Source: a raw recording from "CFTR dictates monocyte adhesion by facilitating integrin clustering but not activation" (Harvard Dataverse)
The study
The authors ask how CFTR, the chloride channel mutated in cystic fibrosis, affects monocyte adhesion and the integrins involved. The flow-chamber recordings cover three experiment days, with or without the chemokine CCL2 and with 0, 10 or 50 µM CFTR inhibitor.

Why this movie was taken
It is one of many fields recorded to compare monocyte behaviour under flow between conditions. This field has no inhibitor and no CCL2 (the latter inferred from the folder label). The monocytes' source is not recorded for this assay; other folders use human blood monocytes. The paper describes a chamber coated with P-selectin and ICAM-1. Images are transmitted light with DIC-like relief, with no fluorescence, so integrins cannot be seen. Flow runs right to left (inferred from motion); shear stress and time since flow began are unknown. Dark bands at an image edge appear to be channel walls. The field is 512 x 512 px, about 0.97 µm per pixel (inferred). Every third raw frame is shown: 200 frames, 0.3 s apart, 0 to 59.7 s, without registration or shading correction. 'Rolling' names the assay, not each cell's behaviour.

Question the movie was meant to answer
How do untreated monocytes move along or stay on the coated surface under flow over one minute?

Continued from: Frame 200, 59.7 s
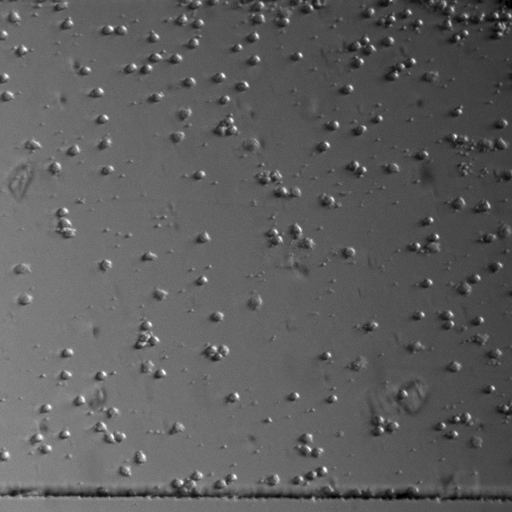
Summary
Monocytes resist flow here by balancing short-lived bonds against drag, probably P-selectin binding PSGL-1, while some cells hold more firmly. At 0.0 s many cells already occupied the floor. By 3.9 s two behaviours were clear: just over half were stationary, and most of the rest rolled at about 1–5 µm/s past neighbours that did not move. Rolling was smooth for some cells (20.1 s) and jerky for others. Slips of 10–40 µm were often followed within about a second by slowing, including on open surface, as expected when bonds fail and re-form. One cell probably leapt about 105 µm before slowing (23.1 s). A single rough cell probably alternated creeping and slips of 25–40 µm from 26 to 47 s. The other rollers kept their pace during the clearest bursts of slipping (34.5 and 51.0 s), so bonds failed cell by cell rather than in flow surges. Contact with fixed cells often braked rollers for seconds, but most then rounded their partners or detached. Linked cells shared load: the central trio loosened from about 24 s, pivoted and slipped together, then vanished at 38.7 s. Long-held cells also released (15.0, 38.7 and 55 s). About two-thirds of the cells that were still at the start could be followed in place to 55 s, without clear spreading.

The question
Largely answered for this field. Untreated monocytes without added CCL2 roll, slip, pause beside others, detach or stay fixed throughout. Tracked over 3 s windows, about 54% are stationary early and 59% late, with rollers' median speed steady at 2–3 µm/s. Vanished cells cannot always be matched to those reappearing. Holding varies between fields: about half the cells kept their place for 3 s here, but under a fifth did in another untreated field of the same day, and about two-thirds in one field with CCL2. One field therefore cannot stand for the condition. The movie does not show whether holders use integrins, P-selectin or nonspecific attachment. In neutrophils, P-selectin contact can itself activate beta-2 integrins within a second locally and within a minute over the cell [PMC9692129], so integrin use without chemokine is plausible. Nor can one untreated field show what CFTR does; that needs comparison with the inhibitor and CCL2 fields.

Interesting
1. Holders look rougher than rollers at every time tested, and their measured texture does not change up to 55 s. Roughness therefore existed before the recording rather than developing during it. It could mean activation, early shape change, damage or nonspecific sticking. Confidence: high for the contrast, low for its cause. Viability dye, integrin-activation antibodies and uncoated or ICAM-1-blocked chambers would separate these.

2. Anchored cells brake rollers without keeping them, and linked cells slip together. Cell-to-cell tethers, perhaps L-selectin with PSGL-1, could spread load; collision or sheltered flow could also act. Departing cells may also knock others loose: a rough cell in place since the start was displaced in the same 0.3 s that the central trio left. Confidence: high for braking, low for mechanism. Compare L-selectin or PSGL-1 blockade and inert beads fixed at similar spacing, scoring pause times.

3. The field loses about a fifth of its cells over the minute, mainly rollers (about 105 to 72 tracked) rather than stationary cells (about 129 to 118). Counts rose instead in the other untreated field and the CCL2 field examined, so the loss is not general. Local supply may be falling, or weakly bound cells washing out. Confidence: high for the fall, low for the cause. Track arrivals and losses with logged inlet concentration and shear.

